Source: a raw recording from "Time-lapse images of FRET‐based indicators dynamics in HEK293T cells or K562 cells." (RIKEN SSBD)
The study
Clustered protocadherins are cell-surface adhesion proteins involved in neuronal self-recognition. The collection tests FRET indicators of protocadherin binding between cells, comparing original with optimized linkers and matched with mismatched protocadherin pairs. Each movie is a one-minute close-up of one donor-acceptor cell contact.

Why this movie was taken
It is one of several recordings of the matched, optimized-linker pair. Two separately transfected HEK293T populations were mixed and imaged live 24 h later: one expresses mouse γB2 with the donor mTurquoise2 in EC1, the other γB2 with the acceptor Venus in EC5; both lack the intracellular domain. Top, cyan: donor (405 nm excitation). Bottom, yellow: acceptor excited directly at 515 nm, not a FRET channel. Both panels show the same 27.6 x 7.2 µm field, one confocal plane (60x), 0.046 µm per displayed pixel (raw 0.138). 60 frames, about 1.03 s apart, 0 to 60.8 s. Between frames 10 (9.3 s) and 11 (10.4 s) a full-power 515 nm pulse was aimed at an undrawn 2.8 µm circle, about 41% from the left and 35% from the top of each panel. Lightly smoothed; fixed contrast per channel; no drift or fading correction; brightest pixels saturate; temperature unknown.

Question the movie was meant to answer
Does donor signal in the targeted spot change when Venus there is bleached, and how do both channels behave inside and outside the spot over the minute?

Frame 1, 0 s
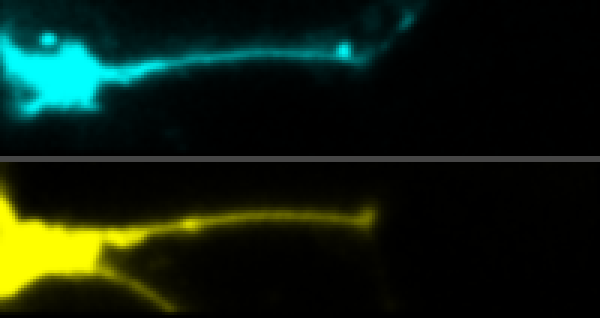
Two HEK293T cells are holding each other through γB2 protocadherin. In structural work on clustered protocadherins, EC1–EC4 of matched molecules bind antiparallel across the gap, while cis contacts nearer the membrane help assemble them into a zipper-like lattice. That geometry should bring mTurquoise2 in one cell's EC1 close to Venus in the partner's EC5. The truncated proteins lack their intracellular domain, so adhesion here rests on the extracellular and membrane regions.

Both proteins line the same thin, gently arched junction, about 12 µm long. Where it ends, the membranes part: the donor cell's edge climbs away and Venus-bearing membrane turns faintly downward, with another Venus-only edge leaving near the opposite end. The donor cell therefore probably lies above and the acceptor cell below. A mass saturated in both channels at one end may be dense or folded contact, but its levels cannot be compared. The donor-only spots are perhaps vesicles or small membrane protrusions.

Venus is still intact along the junction. Overlap shows that both proteins are there, not that they are bound. The pulse will test this mid-junction: if Venus is draining energy from mTurquoise2, destroying it should brighten the donor locally, and any later Venus recovery would report exchange of molecules.

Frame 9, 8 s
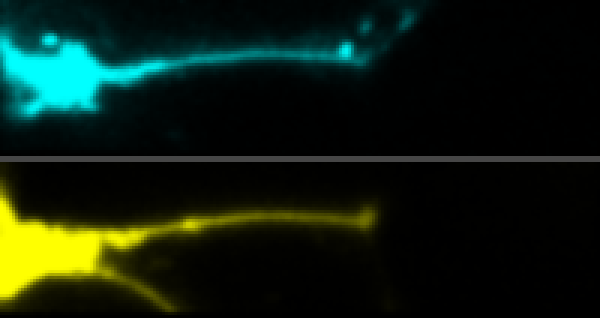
The two cells keep their adhesion essentially unchanged through these 8 s. The γB2 junction keeps its arch, length and end points. mTurquoise2 along it stays level within frame-to-frame flicker, while Venus dims by about 4%, as routine imaging would fade it. That steadiness describes the population only: single molecules could be diffusing or swapping partners while the totals stay level. It gives the baseline the test needs, because a sudden local change after the pulse could not be put down to a junction already moving or fading.

The one livelier place is the donor cell beside the end where the membranes part. A second small mTurquoise2 spot, barely visible at first, becomes distinct by about 3 s, dims again around 5–7 s and is distinct once more at 8 s, shifting by a few tenths of a micrometre, while the brighter spot at the junction barely moves. The flickering spot has no visible Venus partner, so it is probably a donor-cell vesicle or membrane fold bobbing through the focal plane, rather than bound complexes pulled off the junction.

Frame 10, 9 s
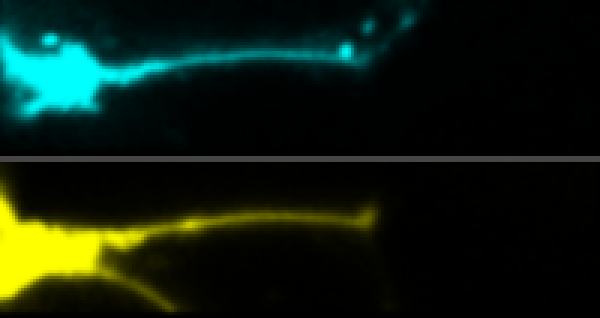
The junction did not visibly change in this last second before the pulse. γB2 still joins the two cells along the same arch, and mTurquoise2 and Venus keep their earlier levels within flicker. In the donor cell, the small free spot shifts by a fraction of a micrometre while the brighter one at the junction stays put. That probably fits a loosely held vesicle or membrane fold, though a slight focus change could look the same.

At the mid-junction target, both proteins are present and neither signal is saturated, so a loss of Venus or a gain in mTurquoise2 could be read there. If many donors are paired closely with Venus, today's mTurquoise2 level is already a partly quenched one, but brightness alone cannot show that. The saturated mass at the junction's end cannot serve as a quantitative control; the unbleached thin junction on either side can.

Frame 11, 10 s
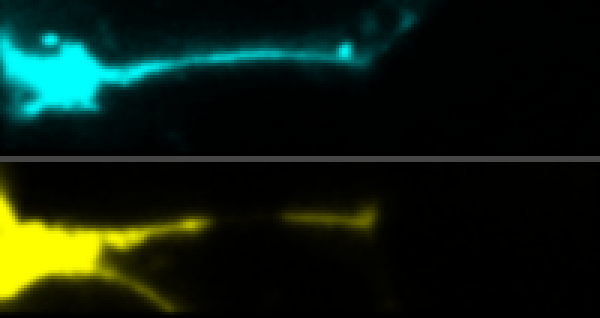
The γB2 proteins are now showing that they sit close together across the junction: where Venus has just been destroyed, mTurquoise2 brightens. Venus falls to about a tenth over a stretch some 3.5 µm wide at mid-junction, slightly wider than the targeted circle, while mTurquoise2 rises by about 45% over the same stretch and stays within a few percent of its earlier level on either side. The arch itself has not moved, so this is probably dequenching: donors that were passing energy to Venus, within roughly 10 nm, now emit it themselves. That fits matched EC1–EC5 pairing better than mere overlap does. Two artefacts are alternatives: bleached Venus turning into a cyan-emitting product, or the pulse brightening the donor directly, which added 10–15% to other cyan proteins (PMC3072413). One frame also cannot exclude flicker, though the jump is far larger than the flicker before the pulse.

The Venus gap still has fairly sharp edges, so little intact acceptor has moved in within about a second. The proteins themselves are probably still bound, since bleaching removes Venus's fluorescence, not γB2.

The donor cell's free spot has dimmed well outside the target, probably by leaving focus.

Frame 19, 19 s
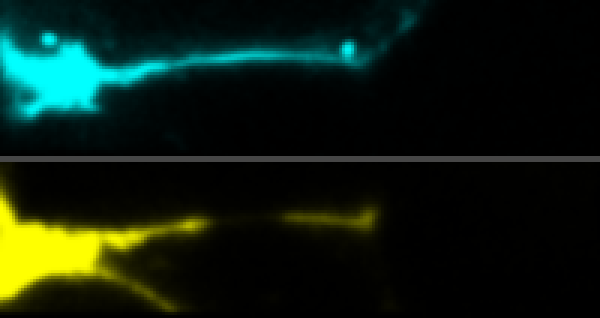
The γB2 junction is holding its molecules nearly in place. Nine seconds after the pulse, the Venus gap is as wide as before, about 3.6 µm, with edges still fairly sharp. The trace inside, about a tenth of the earlier level, gained only two or three percentage points in the first few seconds and then levelled off. It rose evenly across the gap rather than from the edges, so it probably reflects Venus molecules leaving a reversible dark state more than fresh acceptors arriving. A freely diffusing membrane protein would probably have blurred the edges noticeably by now, so most acceptors in the flanking junction are probably trapped. Because these proteins lack their intracellular domain, the restraint most likely comes from trans binding and cis packing outside the cell, consistent with a zipper-like lattice, though crowding could contribute.

mTurquoise2 stays raised over the same stretch while the arch keeps its shape. That persistence makes one-frame flicker an unlikely explanation and fits donors still sitting beside dark Venus, unquenched because few intact acceptors arrive. It does not exclude a stable cyan-emitting Venus photoproduct.

The donor cell's free spot has faded further, while the spot on the junction has moved only slightly.

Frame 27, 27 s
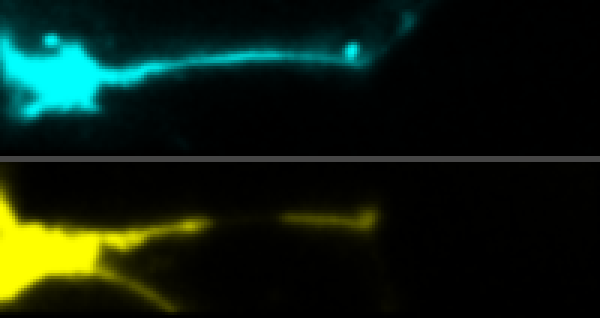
The γB2 junction stays locked, with most acceptors still not exchanging 17 s after the pulse. The Venus gap keeps its width and fairly sharp edges, with only a faint trace inside. In other cells, freely diffusing membrane proteins often move at about 0.1 µm²/s; at that rate acceptors would have spread nearly 2 µm by now and filled much of the gap. This strengthens the case for trapping in bound assemblies, and gives no sign that fresh acceptor is arriving from elsewhere on the cell.

mTurquoise2 remains raised at mid-junction, without a decline that stands out from flicker, as expected while its Venus partners stay dark. This steadiness does not show that donors are immobile too: a donor moving into the gap would also be unquenched there.

The donor cell's spot on the junction steps about 0.2 µm toward the end where the membranes part, within the first 2 s or so, and then holds there. The arch meanwhile shifts only a few hundredths of a micrometre, so the spot is probably a loosely held vesicle or fold rather than part of the lattice.

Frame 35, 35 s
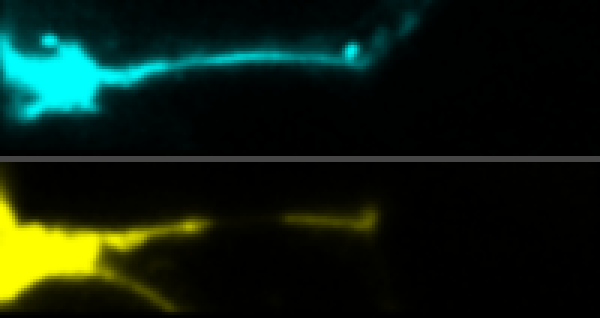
The γB2 junction is still locked, while the donor cell's unbound membrane beside it keeps moving. About 25 s after the pulse, the Venus gap has not visibly narrowed and mTurquoise2 is still raised across it, so acceptor exchange remains too slow to restore quenching. The bound assemblies therefore appear to outlast this interval, although individual bonds could open and re-form within the lattice unseen.

Just past the junction's end, where the donor cell's edge climbs away, a faint mTurquoise2 patch emerges from about 32 s and is distinct by 35 s, between the junction and a patch already on that edge. It has no visible Venus partner, so it is probably a ruffle, fold or vesicle of free donor membrane moving into the focal plane, rather than new adhesion. The contact is neither visibly lengthening nor peeling here. It sags as a whole toward the acceptor cell, both proteins together, by about 0.05 µm in this interval and most at its free end, which could be slow cell movement or stage drift. The spot on the junction has stopped moving along it, which suggests a small jitter rather than sustained transport.

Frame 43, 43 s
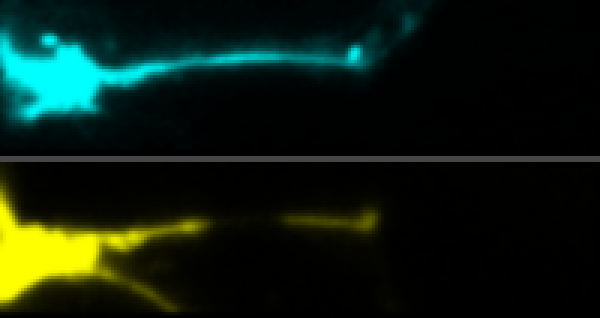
The γB2 lattice still holds most of its acceptors in place 33 s after the pulse. Venus has not refilled the mid-junction gap, and neither edge visibly softens in this interval. Compared with just after the pulse, only the edge facing the dense mass is slightly blurrier, by about a tenth of a micrometre, while the edge facing the contact's free end is as sharp as it was. mTurquoise2 remains raised across the gap, so donors there probably still sit beside dark Venus. A small, slowly exchanging fraction remains possible, but it is not enough to restore visible quenching.

The donor cell's free membrane stays the more changeable part. The faint mTurquoise2 patch just beyond the junction has dimmed, while the one farther along the climbing edge persists. Without a Venus counterpart and without any extension of the arch, the patch behaves like a fold or vesicle leaving focus, not a new adhesion. The bright spot shifts only about 0.15 µm toward the junction's end and closer to the contact line, which fits jitter of a loosely tethered structure.

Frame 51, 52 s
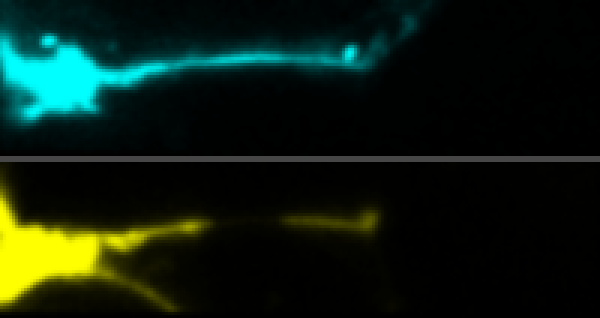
The γB2 junction still holds most of its acceptors in place about 42 s after the pulse. The gap's free-end edge is as sharp as before, the edge facing the dense mass blurs at most marginally more, and the faint trace inside has not grown. If partners open and re-bind during this time, they probably do so locally, without carrying many acceptors along the contact. mTurquoise2 remains raised over the gap, still in step with the missing Venus, which fits lasting dequenching but cannot by itself rule out a stable photoproduct.

The donor side of the contact changes near its free end. Over these 8 s, about 1 µm of unbleached junction just inside the bright spot gains mTurquoise2, ending some 20% above its level before the pulse, while Venus there goes on fading slowly. That small fading could release only a little quenched donor, so extra donor-cell membrane or a fold has probably come into focus against the contact. The bright spot reverses its earlier creep, moving about 0.2 µm back along the junction, away from its end, which supports a loosely tethered vesicle or fold rather than directed transport. Just beyond the junction, the faint donor-only patch becomes a little clearer again, still without visible Venus, so free membrane is probably flexing through the focal plane rather than forming new contact.

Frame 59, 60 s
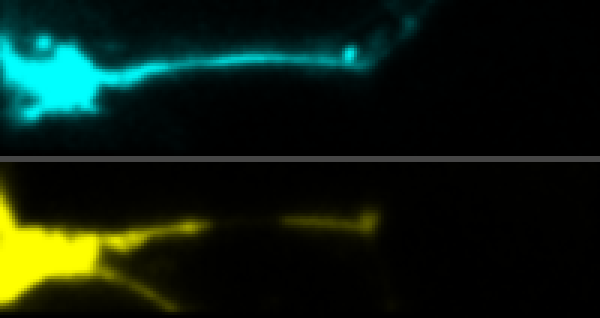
The γB2 junction ends the recording still locked. Fifty seconds after the pulse, most acceptors have not exchanged: the Venus gap keeps its width, about 3.7 µm, and fairly sharp edges. The flanking Venus is now about 20% dimmer than just after the pulse, but the acceptor cell's unpaired membrane has faded by a similar amount, so this is mostly wear from imaging rather than acceptors draining into the gap. At 0.1 µm²/s, acceptors would by now have spread about 3 µm, close to the width of the gap, so the trapped pool probably moves many times more slowly. mTurquoise2 remains strongest across the gap, without a decline beyond flicker. The test thus favours close donor–acceptor pairing in a stable lattice, though a photoproduct would need a Venus-only or mismatched control to exclude.

At the opposite end, the donor cell's membrane rearranges slightly beside the dense mass. A small spot there steps about 0.3 µm between 53 and 55 s and then stays, while the mass's outline, including a dim notch along its lower margin, keeps its shape. The spot is probably a shifting vesicle or fold, since the arch does not move with it.

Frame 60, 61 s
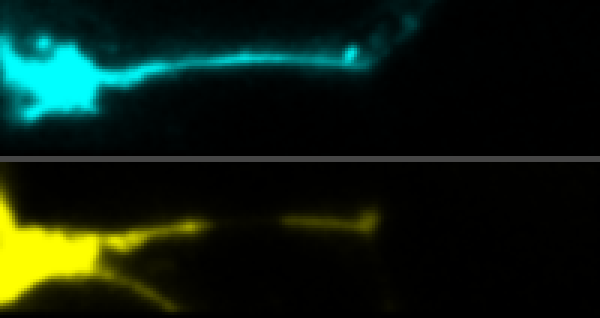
The γB2 junction does not visibly change in this last second. The Venus gap keeps its width, a little over 3.5 µm, and mTurquoise2 stays raised across it. In the donor cell, the spot beside the dense mass holds its new place, so that rearrangement has paused. The spot at the contact's free end only tilts slightly, within its usual jitter.

Over the minute, one local loss of Venus was matched by one immediate, lasting gain in mTurquoise2 of nearly half. The flanking junction showed no such jump, only a later, slower rise of up to 20% over about 1 µm near its free end, which no Venus loss of its own explains. The gain at the target is what donors and acceptors paired across the two cells should do, in assemblies that exchange few acceptors over 50 s. The movie cannot say whether single bonds open and re-form in place, whether donors are equally immobile, or what fraction of molecules is paired. It also cannot separate trans binding from cis packing as the main restraint.

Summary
Two HEK293T cells adhere through matched γB2 protocadherin, whose extracellular domains are known to bind antiparallel between cells (PMC5106212) and pack sideways within each membrane. From 0 to 9 s, mTurquoise2 and Venus lined the same 12 µm contact at nearly steady levels. At 10 s the pulse had destroyed about 90% of Venus over some 3.5 µm of mid-junction, and mTurquoise2 rose there by about 45%. This probably reports donors released from quenching, because they had been passing energy to acceptors close by on the partner cell. Fifty seconds later, Venus had barely returned, the gap edges stayed fairly sharp and the donor remained raised. Most acceptors therefore seem trapped, probably by trans and cis contacts, since the intracellular domain is absent. The contact kept its length but sagged steadily toward the acceptor cell in both channels, by about 0.1 µm near the dense mass and 0.25 µm near the free end; sideways drift alone would not give that tilt. The donor cell's free membrane and spots were more changeable.

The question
The movie clearly answers what the signals do, and partly what that means. Between 9 and 10 s, the targeted junction loses nearly all its Venus while mTurquoise2 brightens over the same stretch, and both changes last to 61 s. Inside, the Venus trace regains only 2–3% of its earlier level, evenly and within seconds, probably molecules leaving a dark state. Outside, flanking mTurquoise2 changes by only a few percent at the pulse; a later 20% rise near the free end is local and separate. Flanking Venus dims about 20% after the pulse, as unpaired Venus membrane does, so this is mostly imaging wear. This supports FRET across the contact, with an apparent efficiency near 0.3 in the spot, where neither channel saturates, if the display's black level is a true zero. Bleaching could also make a cyan product or brighten the donor directly, by 10–15% for other cyan proteins (PMC3072413). Over the whole bleached area the donor gains about 37% here and 23–43% in three sister recordings, but only 14–15% in two with the original linkers, at similar Venus loss. An artefact of the pulse alone is therefore unlikely to explain most of the gain; Venus-only and mismatched controls would settle the rest.

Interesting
1. Acceptors hardly refill the gap over 50 s. They may be held in a lattice exchanging far more slowly than free membrane protein. The related γB4 forms ordered arrays at HEK293 contacts when it lacks its intracellular domain, but not at full length (PMC11830823), so this stability may belong partly to the truncated protein. I am fairly confident of the slow exchange, less so of the lattice, since crowding could contribute and bleaching through the contact's depth limits resupply. Compare recovery on free Venus-bearing membrane, with full-length γB2 and with cis- or trans-interface mutants, and bleach the donor separately.

2. Venus is enriched at the contact's free end and at a point beside the gap, without equal mTurquoise2 enrichment. Acceptors may gather unpaired there, or the membrane may fold. The pattern is persistent; the cause is uncertain. Volume imaging with a membrane dye, and bleaching those sites, would help.

3. Donor-only spots jitter, flicker or rearrange beside the stable contact. They could be vesicles or folds holding unpaired γB2, rather than internalized complexes, which should carry Venus. My confidence is low, since Venus could be quenched in acidic compartments. Surface-only labelling, an endosome marker and pH-resistant fluorophores would test this.

